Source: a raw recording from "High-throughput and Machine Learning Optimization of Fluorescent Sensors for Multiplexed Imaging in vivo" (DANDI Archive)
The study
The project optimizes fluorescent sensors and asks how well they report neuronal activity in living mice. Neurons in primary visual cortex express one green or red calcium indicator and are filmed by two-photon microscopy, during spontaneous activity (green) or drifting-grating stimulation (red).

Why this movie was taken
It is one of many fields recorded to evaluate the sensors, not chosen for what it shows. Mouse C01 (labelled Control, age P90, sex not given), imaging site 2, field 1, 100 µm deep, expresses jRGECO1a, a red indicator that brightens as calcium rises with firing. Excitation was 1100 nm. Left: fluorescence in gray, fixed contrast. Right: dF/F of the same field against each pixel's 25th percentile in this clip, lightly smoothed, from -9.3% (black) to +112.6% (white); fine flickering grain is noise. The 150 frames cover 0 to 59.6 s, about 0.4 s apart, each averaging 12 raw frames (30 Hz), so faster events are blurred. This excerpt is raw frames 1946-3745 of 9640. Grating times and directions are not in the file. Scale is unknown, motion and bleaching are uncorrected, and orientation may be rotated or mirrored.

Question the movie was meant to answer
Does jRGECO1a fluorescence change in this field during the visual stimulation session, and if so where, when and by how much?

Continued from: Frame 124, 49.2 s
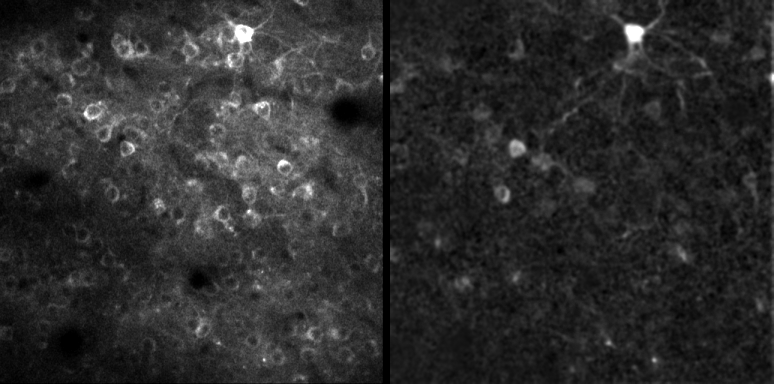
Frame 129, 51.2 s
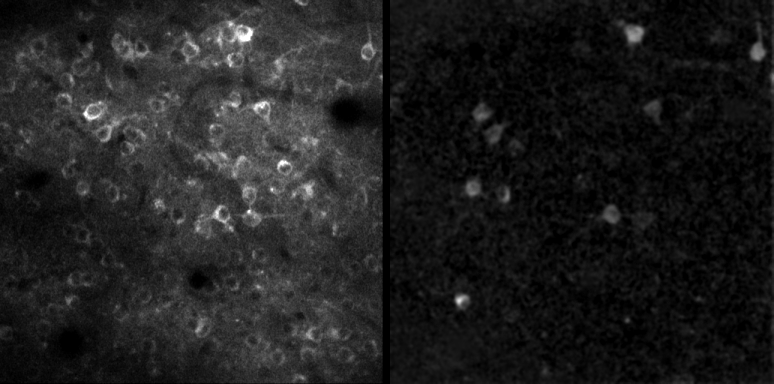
The top neuron's burst ends and firing passes to several other cells. Its long dendrites lose about half their calcium signal by 49.6 s and the rest by 51.2 s, while its soma dims only slightly at first and is still raised at 51.2 s. Some of the lag may be hidden because the soma starts at the display ceiling. One short segment, in line with a fading dendrite, stays bright through 50.0 s; it may be a local dendritic calcium signal or part of another cell's process.

The ring-shaped soma peaks at 50.0 s with a thin descending process, probably after further spikes, while its triangular neighbour fades. A right-edge neuron and its ascending process brighten at 49.6 s, dip at 50.0 s and return at 50.4 s, as expected for two short bursts.

At 50.8 s a small round soma beside the ring and a mid-field soma brighten together, with long thin processes that vanish by 51.2 s, consistent with brief back-propagating bursts. Crossing processes do not prove a connection. A lower-left soma then lights up alone as the diffuse signal falls, which favours real firing.

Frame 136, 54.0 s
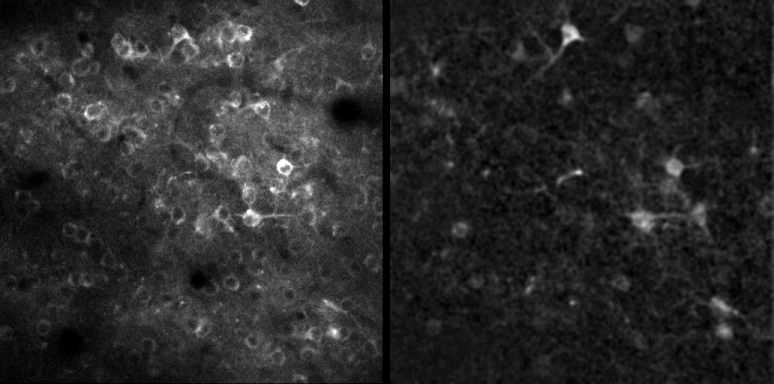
The population quiets for about a second, then firing passes through successive neurons and several rise together. The lower-left soma dims by 51.6 s. At 52.0 s a slender neuron just left of the large vessel brightens with a long ascending process; the neuron with the bright streak beside it stays at baseline, so this is a different cell. Its signal halves by 52.4 s, fitting a brief back-propagating burst.

At 52.4 s a neuron near the top jumps with its dendrites, its nucleus dark, and a left-edge soma fires too. The top neuron dims as a neighbour takes over at 53.6 s and stays bright with a thick descending dendrite at 54.0 s, probably through continued spiking. A triangular right-side neuron leads at 53.2 s, whereas the straight-process neuron beside it and the ring-shaped cell above them climb until 54.0 s. The process joining the first two does not prove a connection.

The short curved process seen at 20.4 s brightens again from 53.6 to 54.0 s, to about +55%, while the mid-field soma beside it stays at baseline. This recurrence without that soma favours local dendritic calcium entry or a process of a cell outside the plane, and makes a chance refocusing unlikely.

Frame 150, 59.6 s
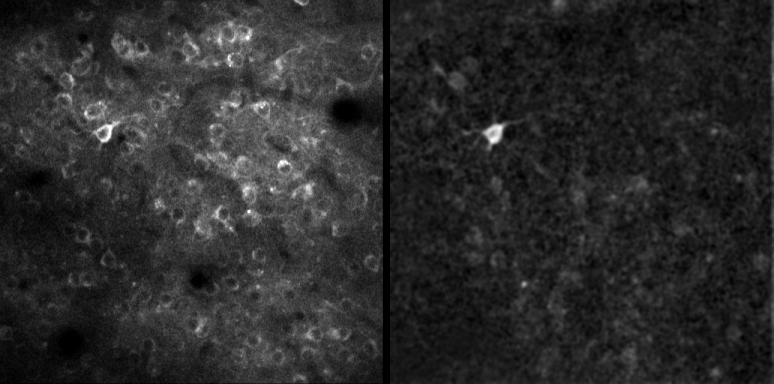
Firing passes through several sets of neurons and ends with one strongly active cell. The 54.0 s group has mostly cleared its calcium by 54.8 s, when a compact soma in the upper mid-field reaches the top of the dF/F scale while the diffuse signal is low, favouring a spike burst. It falls below half by 55.6 s, as two lower-left somata peak. The short curved process fades by 54.8 s and brightens again at 56.0 to 56.4 s, when the mid-field soma beside it is weak, so its origin stays unresolved. A neuron by the large vessel, the one that led at 3.2 s, fires at 56.4 s.

At 57.2 to 57.6 s two upper-left somata, the triangular right-side neuron with long dendrites and the neuron with the earlier streak are active together; back-propagating spikes probably raise the dendritic calcium.

From 58.8 s another triangular, probably pyramidal, neuron leads, its nucleus dark. It is the cell that led at 28.0 s. It dips at 59.2 s and recovers by 59.6 s as most others quiet, probably through renewed spiking. Across the clip, jRGECO1a reports selective transients of at least double baseline, but grating responses remain untestable.

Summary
In these probably layer 2/3 neurons of mouse visual cortex, spikes open calcium channels; calcium binds jRGECO1a and brightens it until pumps and buffers clear it. At first a few neurons take turns, and one beside the large vessel nears the top of the scale at 3.2 s, before roughly a dozen somata rise together around 10 s. Bursts follow around 15.6 to 19 s, with a right-side neuron peaking at 17.2 s and the group at 18.4 s. From 22 to 24 s a burst is concentrated in the left half. Several neurons and their dendrites are strongly active at 28 to 30 s. Activity quiets by 32.8 s, then returns, with peaks near 37.2 and 39.6 to 44 s. A neuron near the top peaks at 49.2 s, and other groups rise near 54 and 57.2 s. At 59.6 s one triangular, probably pyramidal, neuron dominates. Dendrites often brighten with their soma, consistent with back-propagating spikes, and usually dim first. Resting outlines keep their place and sharpness, so movement explains little of this.

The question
The movie answers this partly. Fluorescence clearly changes, in selected somata and dendrites across much of the field, throughout 0 to 59.6 s. Many events are modest; the strongest reach the +112.6% display ceiling, and the fluorescence panel suggests true peaks near +150 to +170% in the brightest cells. Frames at 18.4, 30.0, 49.2 and 59.6 s show this best, because individual cells stand out from dim neighbours. The diffuse signal between cells also rises, by up to about 15% at 18.4 and 28.0 s. It is probably summed axonal and dendritic activity, although some of its changes within one frame are faster than the sensor usually decays. Without grating times, no transient can be assigned to a stimulus, direction or spontaneous activity, and 0.4 s averaging blurs onset times.

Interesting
First, dendritic signals repeatedly fade before somatic ones, as after 17.2, 30.4 and 49.2 s. Thin processes may clear calcium faster, or somata may keep spiking. I am confident of the pattern, less of the cause, since the brightest somata are clipped at the ceiling. Faster volumetric imaging with somatic electrical recording would separate these.

Second, some neurons fire strongly again: the oval right-side cell at 16.8, 30.0, 37.2 and 39.6 s, and the upper-left triangular cell at 28 to 30 and 58.8 to 59.6 s. They could share a stimulus preference with the repeats, or simply be highly excitable. The recurrence is fairly secure, its meaning is not. Aligning the full recording to grating and running records would test it.

Third, one short curved process lights up at 20.4, 54.0 and 56.4 s while the soma beside it is dim or at baseline. It could be local dendritic calcium entry, or a process of a neuron outside the plane; my confidence in the first is low to moderate. Imaging volumes to trace its parent cell, then blocking NMDA receptors, would test it.

